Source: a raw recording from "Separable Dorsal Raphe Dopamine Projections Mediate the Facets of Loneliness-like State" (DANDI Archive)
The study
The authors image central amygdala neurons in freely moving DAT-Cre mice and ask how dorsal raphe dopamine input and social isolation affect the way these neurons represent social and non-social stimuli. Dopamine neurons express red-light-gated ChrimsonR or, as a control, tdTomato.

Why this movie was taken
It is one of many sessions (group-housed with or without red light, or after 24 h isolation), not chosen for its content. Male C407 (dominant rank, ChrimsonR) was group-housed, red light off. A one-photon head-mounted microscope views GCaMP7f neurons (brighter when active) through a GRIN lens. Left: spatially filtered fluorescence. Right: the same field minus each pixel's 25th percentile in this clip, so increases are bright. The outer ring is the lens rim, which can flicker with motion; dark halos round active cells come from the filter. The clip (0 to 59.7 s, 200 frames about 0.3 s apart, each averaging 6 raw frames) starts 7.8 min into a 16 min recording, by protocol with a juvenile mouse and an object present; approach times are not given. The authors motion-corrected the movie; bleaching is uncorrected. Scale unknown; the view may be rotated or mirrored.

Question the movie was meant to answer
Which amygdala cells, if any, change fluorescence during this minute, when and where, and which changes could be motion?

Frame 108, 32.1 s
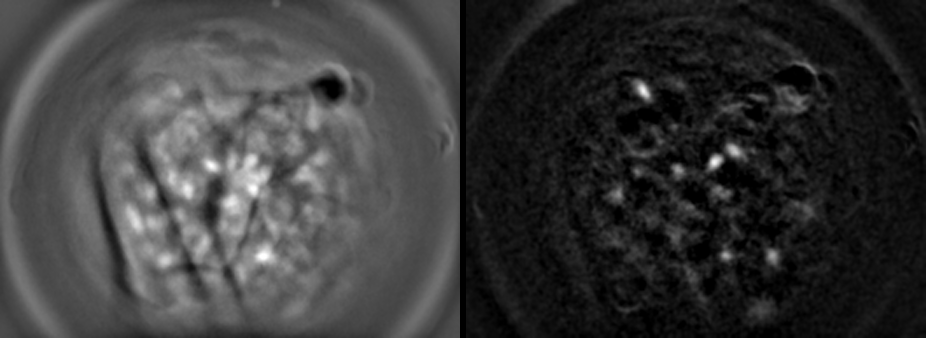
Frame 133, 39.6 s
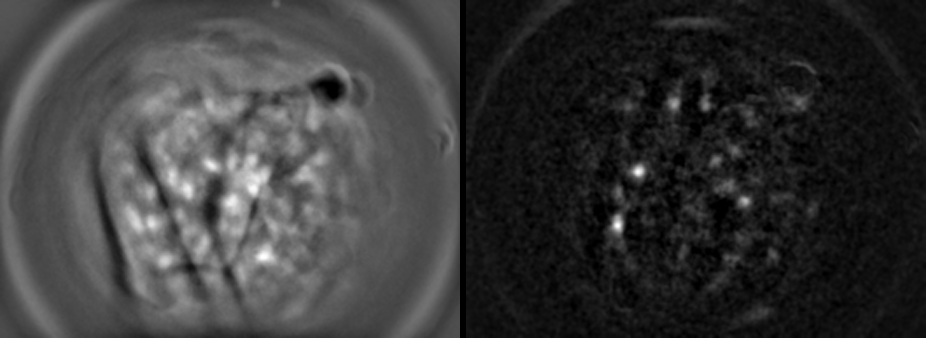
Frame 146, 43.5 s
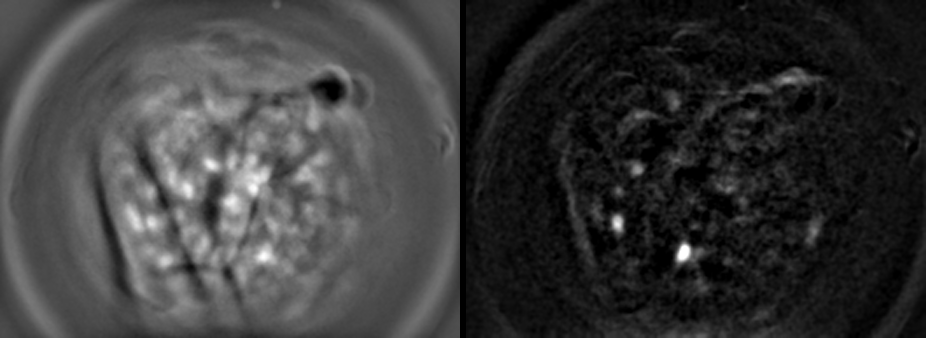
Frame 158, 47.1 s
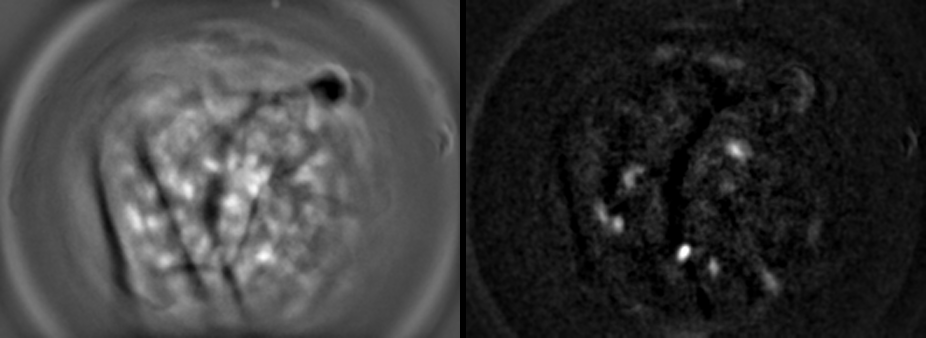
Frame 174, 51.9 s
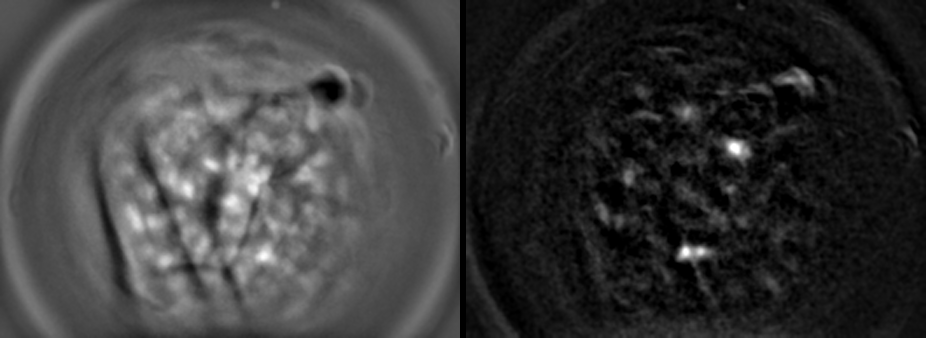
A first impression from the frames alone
Four separated cells appear together near 39 s, a larger co-recruitment than the one near 33 s. Seen: at 37.5 s none of the four stands out. At 39.0 s all four are present, and by 39.6 s they are clear in a nearly quiet field. They then decay differently: one far-side soma stays bright past 42.6 s, and one rimward spot is lost early. Two sites match earlier activity: the rimward soma of the first seconds and the far-side soma of 14 s and 29 s. Inference: a shared input may have recruited a distributed group whose members then followed their own time courses. The summary highlights only the 33 s event. The onset overlaps a tissue shift that peaks near 38.7 s, so motion could have exaggerated the simultaneity.

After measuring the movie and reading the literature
Four amygdala cells overlap, perhaps by chance
Four spots in one mouse's central amygdala really did brighten around 39 seconds, but they started up to about two seconds apart, and one minute of film cannot tell a shared trigger from chance overlap.

What is missing comes first. Whether a shared input recruited these cells needs cup-contact times, head movement, raw frame rate and demixed traces; none could be used here. The coincidence test that could be run is weak: usually five or six sites starting together would be needed for significance, so a real group of four could be missed.

The brightening itself is real in 4 of 4 spots. Measured against their surround after registration, they rise 12 to 34 times frame noise. The spots are clearest at 39.3-39.9 s, when the shift has fallen to 0.02-0.06 display pixels, and at matched shifts elsewhere the sites average far lower. Motion is not wholly innocent: one rimward trace correlates 0.42 with shift outside the event. The different decays are as first described.

'Together' is only partly right. All four half-rises fall within 0.4 s, but the lower far-side cell starts near 36.4 s, the upper at 37.7 s and the rimward pair at 38.1-38.3 s. Two other cells rise just before and after, so the four belong to a longer succession.

Is this beyond chance? An automatic detector found 5 of 31 sites starting within 0.9 s, against 4 of 31 at 33 s. Shuffled event times matched this in 7% of runs, 17% at 1.2 s and 56% at 1.8 s. Across 36 settings 39 s was always the clip's maximum and always above 33 s, but only 2 of 36 reached p<0.05. Earlier firing of the upper far-side cell at 14 and 29 s was not clearly joined by the other three. None of five other movies gave a clean repeat; two exceeded shuffle in frames with visible vessel or shadow changes.

Processing matters. Averaging six raw frames blurs onsets to 0.3 s and can make staggered starts look simultaneous. Baseline subtraction with a fixed display scale hides slow starts, such as the lower far-side cell's. A one-minute excerpt limits the shuffle. None of these would create the spots, which are present in the left panel before subtraction; they could exaggerate togetherness.

Nearest opened paper: PMC6703899 reports modest waking correlations among central amygdala GABAergic cells and stronger ones in cataplexy. In the passages read, the source paper analyses contact responses, not spontaneous coincidence. What is left as new is one event in one animal.

My inference: independently timed transients overlapping in a busy stretch are likelier (0.6) than a common drive (0.3), but the clip cannot settle it.

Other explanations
1. Shared input or common behavioural drive to part of the group. For: 4 of 4 half-rises within 0.4 s; 39 s always the clip maximum; 2 of 36 settings p<0.05. Against: 1 of 4 starts ~1.2-1.9 s before the rest; 34 of 36 settings not significant; no clear recurrence; no behaviour times. About 0.3.

2. Motion or focus change creating the spots. For: shift extreme at 38.7 s, vertical smearing at 39.0-39.6 s, R2's 0.42 correlation with shift outside the event. Against: clear when shift is 0.02-0.06 px, lasting seconds, with different decays, and low at matched shifts. About 0.03; a small influence on apparent onset times remains possible.

3. Signal mixing or out-of-focus light. For: a slow site (152,190) lies between S1 and S2; R1 and R2 are only 30 px apart; no demixing was done. Against: different time courses in all four. About 0.07.

A band-like glow at the top and a patch at lower right are visible in the same frames, not analysed.

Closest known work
Nearest opened: PMC6703899 (passages). Imaging of central amygdala GABAergic neurons with pairwise correlation maps; mean positive correlation ~0.10 in active waking controls, 0.37 in odour-evoked cataplexy. Same: coordination among CeA cells. Differs: sleep/cataplexy, GABAergic cells only, correlation over whole states rather than one event. Left as new: only the timing of four cells in one minute of a sociability test, one animal.

PMC12316461 (opened in passages): same recordings and task; reports contact responses, not spontaneous coincidence.

PMC7529241 (not opened, abstract): social-ON/OFF cells in insular cortex.

PMC8202083 (not opened, abstract): CeA and dorsal raphe imaging in nociception.

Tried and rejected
First detector without enough motion control: an 11-event cluster at 13.5-14.1 s next to the second largest shift, still 7 sites at p=0.0015 with a weak motion mask. I added a persistence test and excluded frame-to-frame jumps (28 of 200 frames); that cluster vanished and 39 s became the maximum. These controls were chosen after seeing that cluster, so I varied them: 12 threshold pairs x 3 windows. The strictest persistence setting drops the 39 s count to 3-5 sites.

C399 and C386 coincidences not accepted as clean repeats after viewing. First control loop failed on C442 for lack of events.

